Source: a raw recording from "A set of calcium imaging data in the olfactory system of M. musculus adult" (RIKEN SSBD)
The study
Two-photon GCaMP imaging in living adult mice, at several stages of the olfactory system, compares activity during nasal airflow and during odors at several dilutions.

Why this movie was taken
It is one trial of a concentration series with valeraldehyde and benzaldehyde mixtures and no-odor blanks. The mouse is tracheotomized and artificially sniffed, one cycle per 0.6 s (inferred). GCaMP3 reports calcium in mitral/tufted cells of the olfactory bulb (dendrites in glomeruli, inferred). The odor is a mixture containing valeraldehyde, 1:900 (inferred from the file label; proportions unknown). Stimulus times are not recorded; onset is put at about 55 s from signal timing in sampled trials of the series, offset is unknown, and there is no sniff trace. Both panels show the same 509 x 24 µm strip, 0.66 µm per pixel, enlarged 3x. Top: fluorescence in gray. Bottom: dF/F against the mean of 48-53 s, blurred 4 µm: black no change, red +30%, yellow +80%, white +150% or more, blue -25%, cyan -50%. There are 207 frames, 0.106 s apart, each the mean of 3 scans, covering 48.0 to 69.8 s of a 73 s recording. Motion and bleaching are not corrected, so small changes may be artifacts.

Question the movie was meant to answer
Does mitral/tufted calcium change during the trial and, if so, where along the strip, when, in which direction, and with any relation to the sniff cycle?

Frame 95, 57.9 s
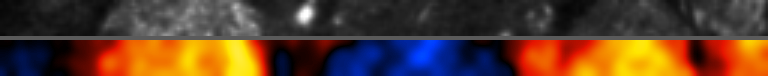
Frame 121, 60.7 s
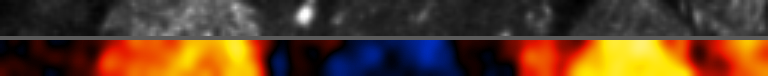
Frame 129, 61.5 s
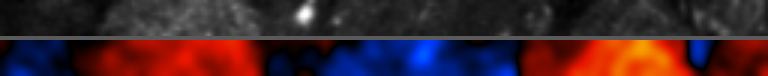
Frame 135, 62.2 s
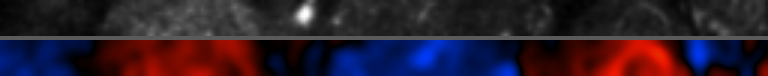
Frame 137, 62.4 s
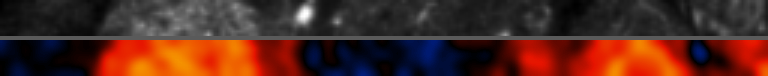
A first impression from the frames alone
A narrow flank beside the main glomerulus reverses sign between waves: near or below baseline late in the first, clearly excited in the second. Seen: the flank rises moderately at 55.2-56.7 s. From 57.9 to 61.0 s it contains a compact area below baseline, although the adjoining broad patch stays far above it. At 62.3-62.4 s it brightens with the broad patch and stays above baseline on most later cycles, fading toward baseline in troughs. The same place brightened focally at 52.3 and 53.5 s, before odor. The notes treat it as spillover from neighbors, but spillover from the broad patch should have been largest in the first wave, when the patch was brightest. Inference: this may be a separate unit, such as a tufted or periglomerular-layer dendrite or the edge of another glomerulus, that is inhibited during odor and fires at offset or in rebound. Main caution: a compact decrease appears on the other side of the bright body in the second wave, so a small shift of that body's halo could contribute.

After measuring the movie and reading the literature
Spot beside glomerulus quiets, then fires again
In one mouse, a small patch of nerve-cell processes beside a large odor-responsive glomerulus fell to or slightly below its resting level late in the odor while the glomerulus stayed active, then became active again for several seconds, probably after the odor ended.

The first reader saw a narrow strip beside the main glomerulus quieten late in the first wave and become clearly active in the second. The second half is firm: +46 to +55% in 6 of 6 column positions, registered or not. The quietening is firm too: the strip is back at baseline or below while the glomerulus is still at +79%. Whether it truly falls below rest in this movie is not settled. Its late mean is -10%, against a cycle SD of 3.8%, but baseline drift predicts -5 +/- 5%, the middle of the strip darkens more, and the drop is mostly lost sniff peaks.

Could processing produce it? Each frame averages 3 scans and the panel is blurred over 4 µm, which mixes some glomerulus signal into the strip and would hide a dip, not make one. One-cycle averages remove sniff aliasing; the gray signal and the panel agree in sign. Contrast offset scales the percentages. The 0.66 µm shift predicts only +1.3%, and accounts for the decrease on the other side of the bright body. The opposite flank of the glomerulus does not behave this way.

The other movies support a separate unit, within limits. Late level follows dilution in 4 of 4 odor trials, highest at 1:8100 and lowest at 1:300, but dilution is mixed with two odor mixtures and the blank, which also responds, breaks the order. In the second wave strip and glomerulus separate in 2 of 4 odor trials, one in each direction: at 1:8100 only the strip is active, at 1:300 only the glomerulus. In the other two they rise together. The full dip-then-rise repeats in 0 of 3 other odor trials; a clear dip in 1 of 3, a second wave in 2 of 3. The blank has neither.

I infer a unit more sensitive than the large glomerulus, which loses drive or is inhibited by strong odor and is excited again after odor offset. Offset time, inhibition, rebound, residual odor and cell identity are untested; the 1:300 trial, with no clear later rise, counts against a simple washout or rebound rule.

This is ordinary in kind. The nearest paper opened, PMC3578271, shows juxtaglomerular cells near glomeruli switching from excited to inhibited with concentration, and rebounding after odor; PMC11908152 shows non-monotonic M/T glomeruli. What is left is the within-trial sequence in M/T-labelled flank neuropil and its post-odor separation from its neighbour, each in single trials from one mouse. The source paper was not readable and may already show it.

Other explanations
1. Spillover from the broad glomerulus as sole cause: 0.05. Against: ratio sign change, mirror flank, late level falls with distance from the edge to -14% at x 276-284. It probably supplies part of the early rise, and may supply part of the second wave at 1:900 and 1:2700, where the two are correlated.
2. Shift of the bright body's halo: 0.03. Predicts +1.3% against about +49%; 1:300 shifts more with little rise; unregistered and registered agree. It does explain the decrease right of the body.
3. Focus change: 0.1. Against: flank texture correlation 0.92-0.98 in the main movie, sniff-locked second wave. Not excludable without a reference channel.
4. Slow drift/bleaching or widespread darkening producing the below-baseline part in the main movie: 0.3. Supported by a check (drift -5.3 +/- 5.4%; middle region -18%). Does not explain the second wave, nor the 1:300 dip (drift -1.4 +/- 5.9%, middle +6%).
5. Loss of sniff-driven input rather than inhibition: 0.45, within the best explanation. At 1:900 peaks vanish and troughs hold; at 1:300 troughs also fall (-12 to -25%), which favours inhibition there.
6. Airflow or valve artefact/contamination contributes to the first wave: 0.5 as a contribution, since the blank responds; not to the second wave (+4.3% in the blank).

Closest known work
Nearest: PMC3578271 (opened), two-photon imaging of juxtaglomerular neurons. It reports ON, INHIBITED and OFF cells; 8 of 492 ON cells became INHIBITED at higher concentration; firing rebounded above the prestimulus level in 4 of 7 inhibited cells; about 80% of responding cells within 20 µm of the glomerulus border; glomerular regions 87% ON, 11% INHIBITED, 2% OFF. Same: location, concentration-dependent switch, post-odor rebound. Differs: synthetic dyes and mixed cell types, 2 s pulses. Left as new: only the within-trial sequence in M/T-labelled flank neuropil, and post-odor activity separate from the neighbour.
PMC11908152 (opened in part): M/T glomeruli in awake mice, nearly half rise then fall with concentration (benzaldehyde included), explained by intra- and interglomerular inhibition. Same: cell class, non-monotonic dependence. Differs: scored during odor; passages read do not treat a post-odor wave.
PMC5890244 (opened in part): sister M/T cells show diverse concentration-dependent excitation and inhibition; first sniff only.
PMC6397952 (not opened, abstract): M/T cells selective for concentration decrements. PMC8059884 (not opened, abstract): diverse glutamate dynamics onto M/T dendrites.

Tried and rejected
Halo shift as cause of the rise. Simple scaled copy of the glomerulus, though the second waves at 1:900 and 1:2700 are correlated with it. Decrease right of the body as biology: shift artefact. Pre-odor flashes: 0 of 2 established. Phase difference between flank and glomerulus: 14 ms or less in size in the second wave at 1:900, 1:2700 and 1:8100, below the 106 ms frame interval; 49 ms at 1:300, also below it. Subtracting the middle region removes the main-movie dip (+8%) but not the 1:300 dip (-25%). Claim of a repeated full sign reversal: dropped, 0 of 3 other odor trials.

